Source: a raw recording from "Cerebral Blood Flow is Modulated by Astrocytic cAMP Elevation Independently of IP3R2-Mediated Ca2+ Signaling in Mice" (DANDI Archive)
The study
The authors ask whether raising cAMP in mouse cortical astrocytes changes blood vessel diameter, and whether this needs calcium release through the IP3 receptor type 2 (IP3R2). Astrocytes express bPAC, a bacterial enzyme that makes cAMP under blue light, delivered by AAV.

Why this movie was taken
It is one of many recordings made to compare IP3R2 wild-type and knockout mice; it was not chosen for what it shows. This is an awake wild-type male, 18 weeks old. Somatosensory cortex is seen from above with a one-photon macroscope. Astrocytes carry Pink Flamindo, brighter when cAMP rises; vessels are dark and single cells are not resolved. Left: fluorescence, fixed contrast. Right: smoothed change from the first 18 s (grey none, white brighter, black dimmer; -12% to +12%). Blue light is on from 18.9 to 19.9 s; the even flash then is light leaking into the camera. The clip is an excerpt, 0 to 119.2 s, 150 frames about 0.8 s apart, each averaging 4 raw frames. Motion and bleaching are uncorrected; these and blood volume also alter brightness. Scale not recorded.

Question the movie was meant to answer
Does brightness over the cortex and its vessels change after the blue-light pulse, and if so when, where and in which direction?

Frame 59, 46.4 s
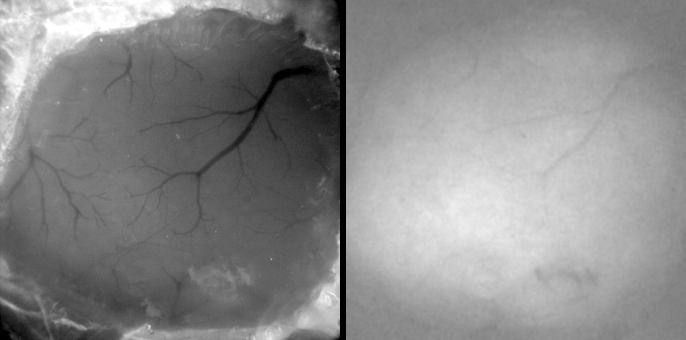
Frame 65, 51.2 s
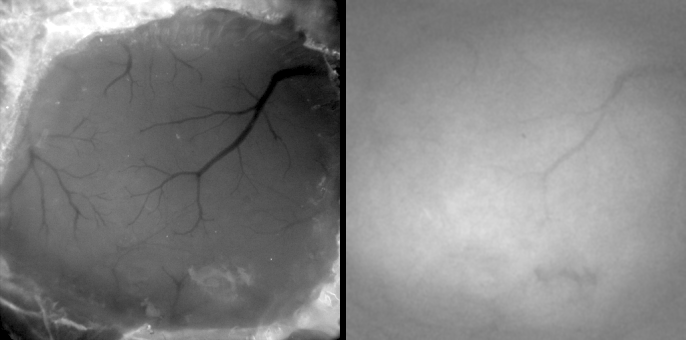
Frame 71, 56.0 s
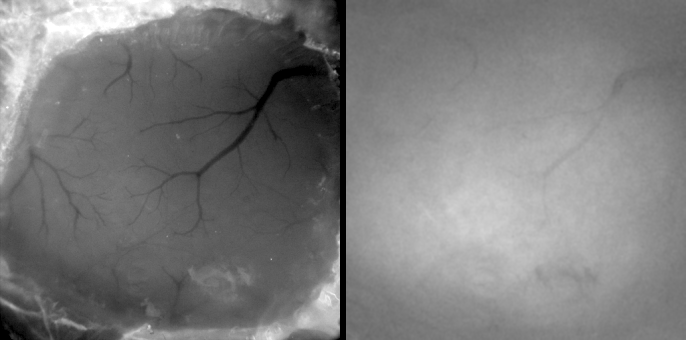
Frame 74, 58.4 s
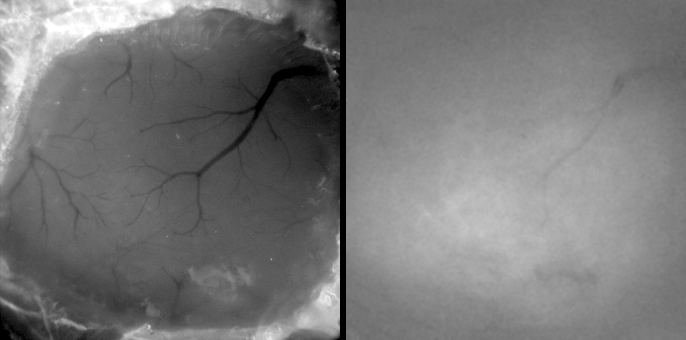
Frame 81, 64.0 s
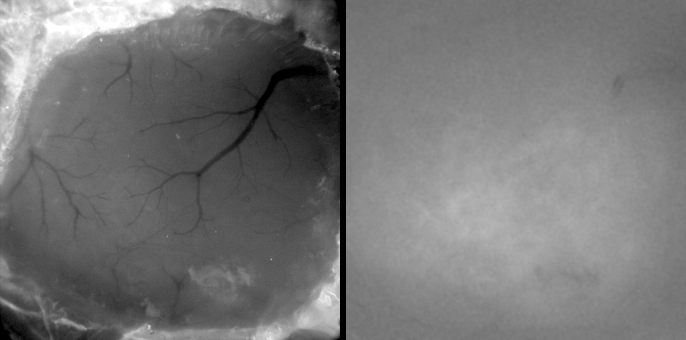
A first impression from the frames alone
One small vessel fork lightens and narrows late, and stays that way after astrocyte cAMP has fallen. Seen: a Y-shaped light trace appears in the change map at about 41 s and comes and goes at first. It is clear by about 56 to 58 s and present in every later frame shown to 119.2 s. It keeps the shape of the fork, sometimes extends up the parent branch (108.8 to 112 s), and has no paired dark edge of the kind a sideways shift gives. Earlier measurements in the notes give 8 to 9% narrowing, with the upper part of the same tree unchanged. Other vessels fluctuate within seconds, so a change lasting more than a minute at one fork stands out. Inference: slow focal constriction at a branch point (mural cell or endfoot control), a lasting fall in local haematocrit, or a local focus or tilt change. It strengthens while Pink Flamindo falls, so it could be a delayed effect of the cAMP episode or recovery from it. Another recording of the same mouse showed only 3 to 4% narrowing there, late, which weakens a stereotyped response.

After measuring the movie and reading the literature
One vessel fork slowly pales and narrows
In one recording of an awake mouse, a single small vessel fork on the brain surface became about 6 to 9% narrower and held about a quarter less blood-like absorption by two minutes, far more than other small vessels there, but without a recording lacking the light pulse the cause cannot be told.

What is missing comes first. There is no trial without blue light, no plasma label, no second wavelength, no record of behaviour and no artery or vein identity, so the cause is untested. The count is one fork, in one movie, with a weak repeat in the only other recording of this mouse.

The change itself is real. The Y in the change map coincides with a dark vessel fork on the left tree. Fitting every measurable vessel piece in the field, the two fork pieces rank first and second of 55 for loss of depth times width, to 0.75 and 0.77 of baseline, and first and third for narrowing, to 0.92 and 0.94. Hand-placed fits give 8 to 9% narrowing. Neighbours keep their width within about 3% and lose 4 to 10% of area. Registration is stable to under a tenth of a pixel, and blur should widen a vessel, whereas this one becomes narrower and shallower. A small local tilt or pressure is not excluded: edges at the fork weaken to 0.87 and limb centres move by 0.12 to 0.14 px. Averaging four frames and resizing affect all vessels alike. The excerpt hides whether the drift began earlier or later reversed.

The timing in the first report is wrong. Width is already at 0.94 by 42 to 56 s, while the cAMP sensor is still bright; absorption fades further afterwards. The trace appears late partly because tissue brightening hides it (inference).

Evidence for a cAMP cause is weak. In rec_16130282 the fork narrows only to 0.96-0.97 late, ranking fourth and fifth of 71, and its earlier narrowing is unremarkable. The fork's blood content relative to neighbours already differed before light in the two recordings, and the low end level here is close to the other's starting level. None of four other mice has a vessel piece with both changes (0 of 39, 74, 88 and 46). One piece of the large top-right trunk here and two in rec_16130282 also pass the threshold, so the fork is not the only vessel that changes. I first thought fork and large trunk moved together, but that correlation disappears without slow trends (about 0.1), while the fork does follow its own parent (about 0.6).

The best reading is slow, spontaneous or state-related narrowing or emptying of one labile segment. Changed haematocrit or oxygenation, cAMP-driven constriction, and local tilt remain possible. The nearest paper opened shows sustained constriction of pial arterioles after neuronal photostimulation (PMC12017770). The source paper itself was not found, and the record does not mention this fork.

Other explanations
1. Fork-specific constriction caused by the astrocyte cAMP pulse, about 17%. For: almost flat width before the pulse; width is at 0.94 by 42-56 s in both main pieces (ranks 2 and 4 of 55). Against: the same early narrowing is not an outlier in rec_16130282 (ranks 11 and 19 of 71), although its display scale had to be wider; immediate narrowing at 22-30 s (0.98) is within the control spread in both movies; no no-light control.

2. Lower local haematocrit or higher oxygenation of the fork's blood, diluted along the parent, about 18%. For: absorption keeps falling after width has nearly levelled, the right limb fades most, and a weak trace extends up the parent. Against: it does not by itself explain the narrowing; one wavelength cannot separate the two.

3. Local tilt, focus or pressure from skull or window, about 14%. For: edge gradient falls at the fork, fork centres move 0.12-0.14 px, and a depth change cannot be excluded. Against: registration is stable and the fork narrows instead of blurring.

4. Direct blue-light effect, about 5%. The published effect is arteriolar dilation with veins unaffected (PMC5290324), opposite in sign.

5. Display, averaging or bleaching artefact, about 1%.

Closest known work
Nearest: PMC12017770 (opened, passages): pyramidal-cell photostimulation dilates and then persistently constricts pial arterioles. Same: slow sustained narrowing of a surface vessel after an optogenetic stimulus. Differs: neurons, identified arterioles, prostaglandin pathway tested. Left as new: only that one fork in one movie narrows and fades much more than its neighbours over about 100 s.
- PMC11931294 (opened, passages): locomotion in awake mice gives a fast total-haemoglobin fall in large draining and meningeal veins. Same: vessel-selective blood-volume loss. Differs: large veins, seconds, locomotion measured.
- PMC6971292 (opened, passages): precapillary sphincters at penetrating-arteriole branch points. Same: control at branch points. Differs: vessels of 3-6 micrometres; the scale here is not recorded.
- PMC5290324 (opened, passages): blue light alone dilates arterioles, veins unaffected; opposite sign.
- PMC10771846 (opened, passages): optogenetic actuation of SMA-negative mural cells changes flow; actuator in mural cells, laser Doppler.
- PMC12096159 (opened, passages): spontaneous vasomotion of individual pial arterioles near 0.1 Hz; faster and oscillatory.
- PMC10487464 (opened, passages): astrocyte Gq calcium does not suffice for functional hyperaemia; calcium, not cAMP.

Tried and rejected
- Large-vein emptying as a shared cause: fork and large trunk lose their correlation after detrending (0.09 and 0.10). Rejected as evidence.
- Onset fits of the fork/neighbour contrast ratio: best onset 10 s in the main movie, before the light, and 6 s or 3 s in rec_16130282. Not used, because neighbours' contrast rises with tissue brightening and mimics a drop at the pulse.
- Laminar plume of paler blood along one side of the parent: the late change there is centred or nearly so. No support.
- Right limb width: too noisy (pre-pulse SD 0.14 px); only its depth and area are used.
- First segment survey failed on a library argument; rerun.
- Raw, averaging and excerpt effects: four-frame averaging (0.8 s) and resizing act equally on all vessels and cannot select one fork over 100 s; the fixed-contrast panel was converted back from gamma 0.7. The excerpt does limit the claim: raw frames before and after it were not seen, so a longer drift or later recovery could be hidden.

